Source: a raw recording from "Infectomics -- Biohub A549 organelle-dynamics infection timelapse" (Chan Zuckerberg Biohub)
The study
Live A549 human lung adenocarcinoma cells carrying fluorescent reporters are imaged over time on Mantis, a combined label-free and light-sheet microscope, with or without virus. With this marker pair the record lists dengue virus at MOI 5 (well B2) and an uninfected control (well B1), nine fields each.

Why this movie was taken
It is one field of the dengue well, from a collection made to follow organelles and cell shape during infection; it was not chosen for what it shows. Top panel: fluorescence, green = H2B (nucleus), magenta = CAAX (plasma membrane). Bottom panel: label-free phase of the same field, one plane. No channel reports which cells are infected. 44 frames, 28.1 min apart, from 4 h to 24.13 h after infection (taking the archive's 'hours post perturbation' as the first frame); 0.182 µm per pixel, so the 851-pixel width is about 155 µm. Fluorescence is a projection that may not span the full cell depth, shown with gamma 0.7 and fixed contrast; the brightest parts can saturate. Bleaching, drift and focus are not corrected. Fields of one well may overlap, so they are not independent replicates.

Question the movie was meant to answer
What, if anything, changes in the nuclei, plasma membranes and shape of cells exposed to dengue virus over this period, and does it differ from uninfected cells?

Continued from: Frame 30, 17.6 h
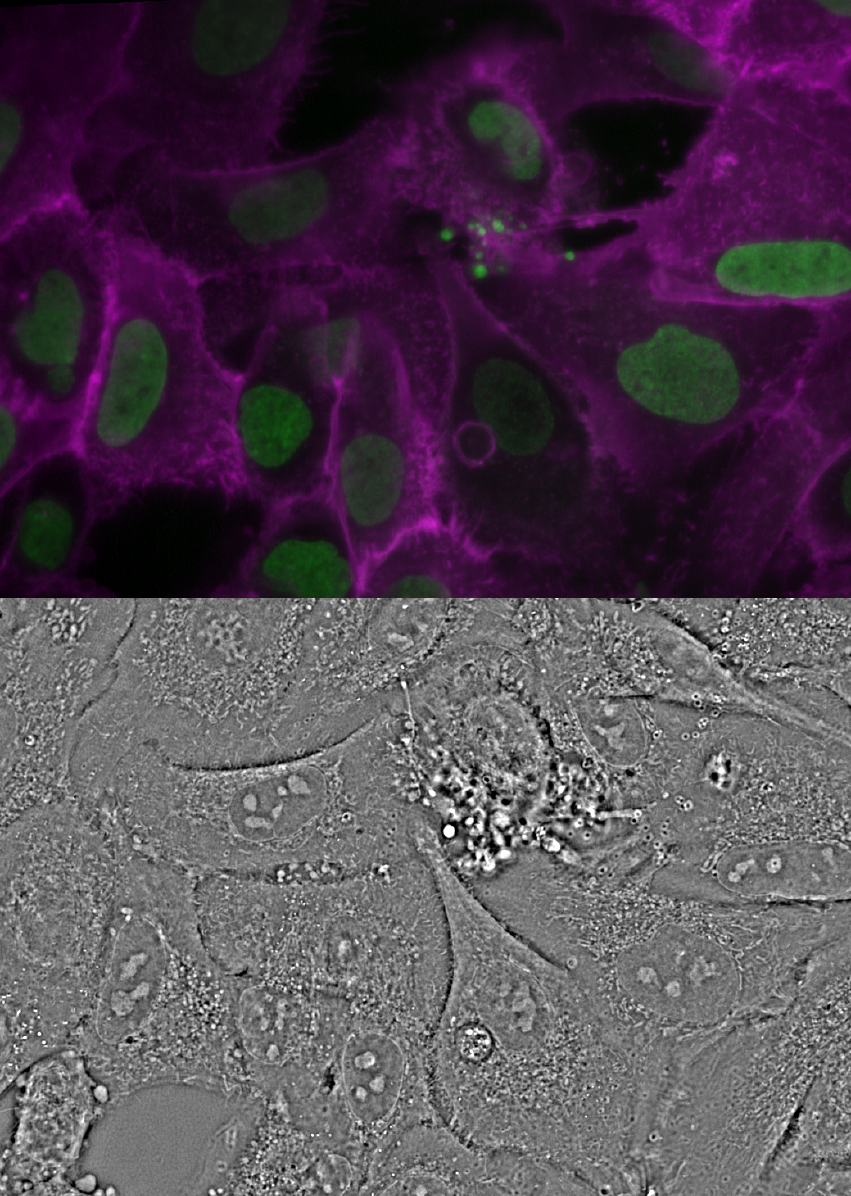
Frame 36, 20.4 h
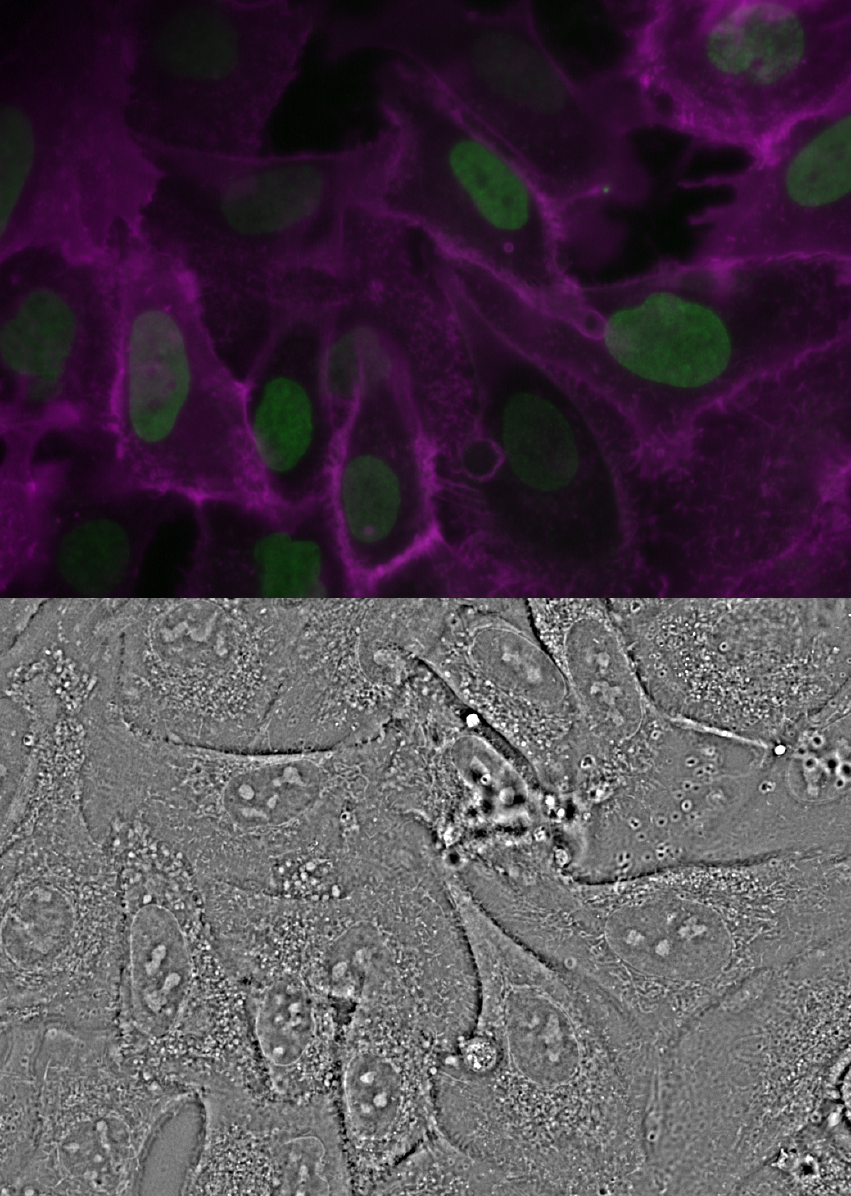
The monolayer is clearing or dispersing its dead cell while neighbours reorganise around the site. About ten H2B-bearing apoptotic spheres remain until 19.0 h, then only two or so are visible from 19.5 h and about one at 20.4 h, and the refractile debris compacts around the large-lamella cell's nucleus. That cell may be engulfing and digesting the fragments, as epithelial cells can elsewhere, but chromatin decay or fragments floating off would look similar. Its indented nucleus smooths, its perinuclear CAAX patches fade, and it extends a process over its right-hand neighbour.

At the upper edge, a cell divides. It retracts on CAAX-lined fibres at 18.5 h with its H2B already in a ragged chromosome mass, appears at 19.0 h as a smaller round body with compact chromatin, and respreads by 19.4 h. This is probably one daughter, with its sister out of view.

The blebbing lower-left cell flattens, shows clear nucleoli and helps reduce the empty space to a sliver, as expected of a daughter re-entering interphase. The CAAX ring persists, but the cell margin has withdrawn to it, so its contents may sit in a pocket at the cell edge rather than deep inside. Death and division side by side still cannot be assigned to dengue.

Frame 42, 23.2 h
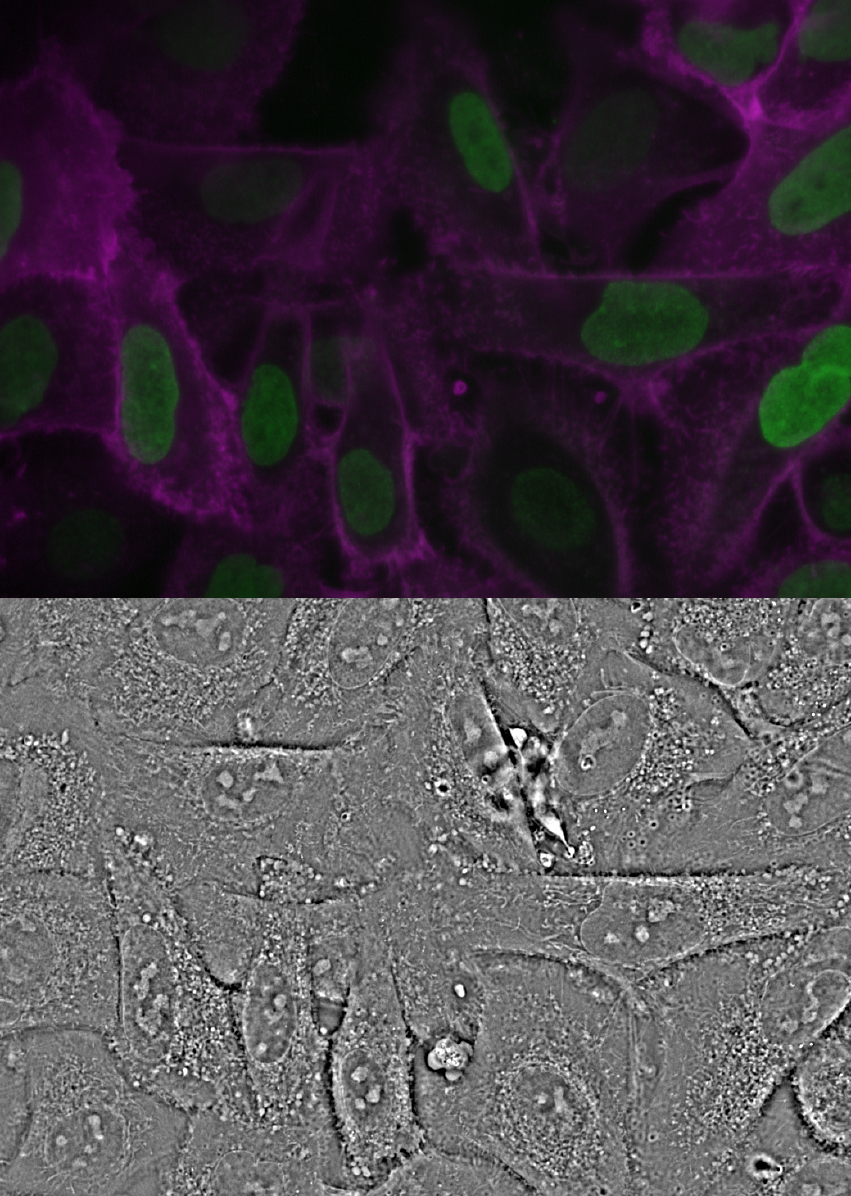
The monolayer closes its last empty space while its cells divide and remodel contacts. The lower-left sliver disappears by 22.3 h. A weakly labelled cell migrates about 20 µm past the large-lamella cell, helping narrow the poorly labelled window there to a slit. The last distinct H2B-bearing apoptotic speck is lost by 21.8 h, and refractile debris packs between these cells, so clearance continues without proving engulfment.

The upper-right cell divides. It rounds on retraction fibres at 20.9 h with its chromatin clumped, and by 21.3 h two blebbing daughters with compact H2B lie apart. They respread by 23.2 h, one with a strongly lobed nucleus, probably because its envelope re-formed round an uneven chromosome mass.

The cell with the dim nucleus loses its tapered process around 22.3 h and develops a broad, rounded margin, probably through adhesion release and actomyosin contraction. From 20.9 h the object in its CAAX ring turns bright, lobulated and haloed again and stays outside that margin while the ring fades. A pocket that opened, or expelled its contents, fits this better than a sealed digestive vacuole.

A strongly H2B-labelled cell enters with a bilobed nucleus, or two overlapping ones. None of this is specific to dengue.

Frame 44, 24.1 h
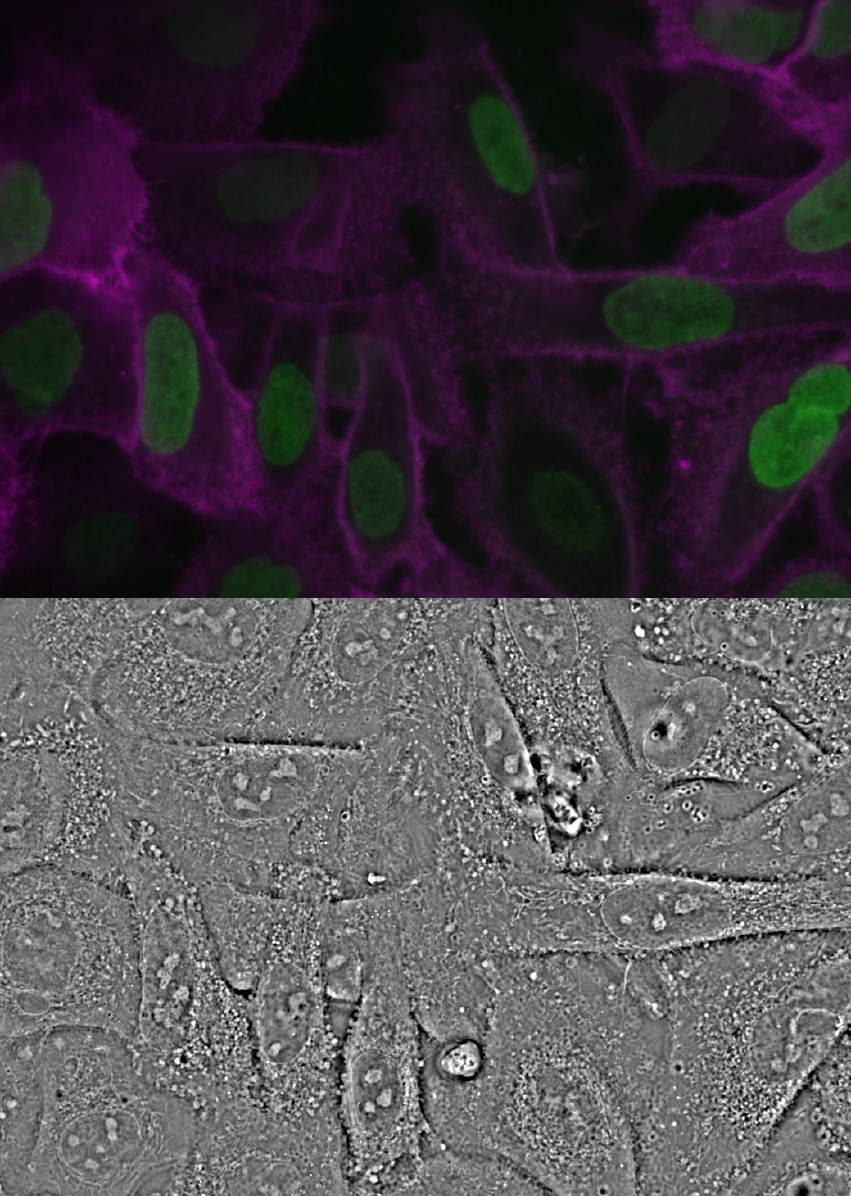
The weakly labelled cell that had moved past the large-lamella cell now pulls back. Its nucleus shifts about 12 µm beyond the few-micrometre displacement shared by the field, and its edges become thick and sharp in phase, as expected if actomyosin contraction outpaces adhesion. The poorly labelled slit reopens, and the debris stays behind. A dense phase spot over its nucleus could be a vacuole or adhering debris.

Below, the elongated cell straightens its lower margin and its nucleus slims, leaving a fine CAAX-bearing fibre. The dim-nucleus cell's sharp rounded margin flattens out, probably as it respreads toward that neighbour. The lobulated debris compacts to a round body, still uncleared. In the bilobed nucleus, H2B brightens where the lobes meet, favouring two overlapping nuclei, though a fold remains possible.

By 24.1 h the visible nuclei keep their nucleoli and the cells remain adherent and motile. No shared infection-like change is evident, but an effect can be judged only against uninfected fields and an infection marker.

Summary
A549 cells keep a thin epithelial sheet by migrating, overlapping, dividing and replacing lost cells. H2B follows their chromatin, and CAAX follows mainly their surface membrane. From 4 to 9 h, cells extend lamellae, exchange contacts and pull out of old ones, leaving retraction fibres at 7.3 h. A newcomer wedges into the upper-right group by 9.1 h and leaves again from 13.4 h.

The central cell rounds and forms a chromosome plate at 12.0 h, splits within one frame, and its daughters respread with clear nucleoli by 13.4 h. A second division runs from a plate at 16.2 h to separated chromatin at 16.6 h. Others follow at the upper edge (18.5–19.0 h) and upper right (20.9–21.3 h), and probably at lower left by 17.1 h. One cell probably dies by apoptosis between 15.7 and 16.6 h. Its H2B fragments disappear by 21.8 h, but phase-visible debris remains. The last cell-free space closes by 22.3 h, and cells still contract and spread at 24.1 h. H2B and CAAX dim widely, as they also do in uninfected fields, probably through bleaching; nuclei dim unequally, so other factors may contribute.

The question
This movie answers the question partly. Most nuclei remain smooth or mildly lobed with nucleoli from 4.0 to 24.1 h, chromosomes segregate in several cells (12.0–12.4, 16.2–16.6 and 20.9–21.3 h), and 15.7–16.6 h shows one death. Cell margins change throughout, but individually rather than as a shared, time-locked response. Three uninfected fields also show completed divisions, lamellar remodelling and reporter dimming, so none of these marks dengue. I recognised no comparable fragmenting death in those controls, although one has persistently rounded, blebbing cells, whereas another dengue field has at least two refractile collapses. These fields are too few, and too dependent within a well, to show an effect. Infected cells are not identified, and in other A549 work virus output peaked as early as 24 h but death became prominent only around 48 h (PMC3817122), so later effects may be missed.

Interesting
1. A refractile, H2B-free remnant sits between the central cells in the early hours, then lies inside a CAAX ring of about 8 µm from 12.4 to 20.4 h, and is exposed and lobulated again from 20.9 h. The dim-nucleus cell probably enclosed it in a membrane pocket that later opened; I am moderately confident. Z-stacks with a membrane-impermeant dye would separate a pocket from a sealed vacuole.

2. The dead cell loses visible H2B hours before its refractile debris clears, and CAAX rings surround its fragments at 16.6–17.1 h. Neighbours may digest chromatin first, but fragments could float off or bleach. I am confident of the order, not the cause. Caspase and annexin V reporters, with a pH-sensitive label on the dying cell, would test engulfment.

3. Bright phase granules become denser, from about 14 per 100 µm² of cell area near 7 h to 21 near 23 h. They may be lysosomes or lipid droplets. Uninfected fields rise too, from 16–18 to 22–24, so time in culture or imaging is the likelier cause, and a dengue share is unproven. LysoTracker and a lipid dye, dengue NS3 or E staining, and controls with less light exposure would test this.

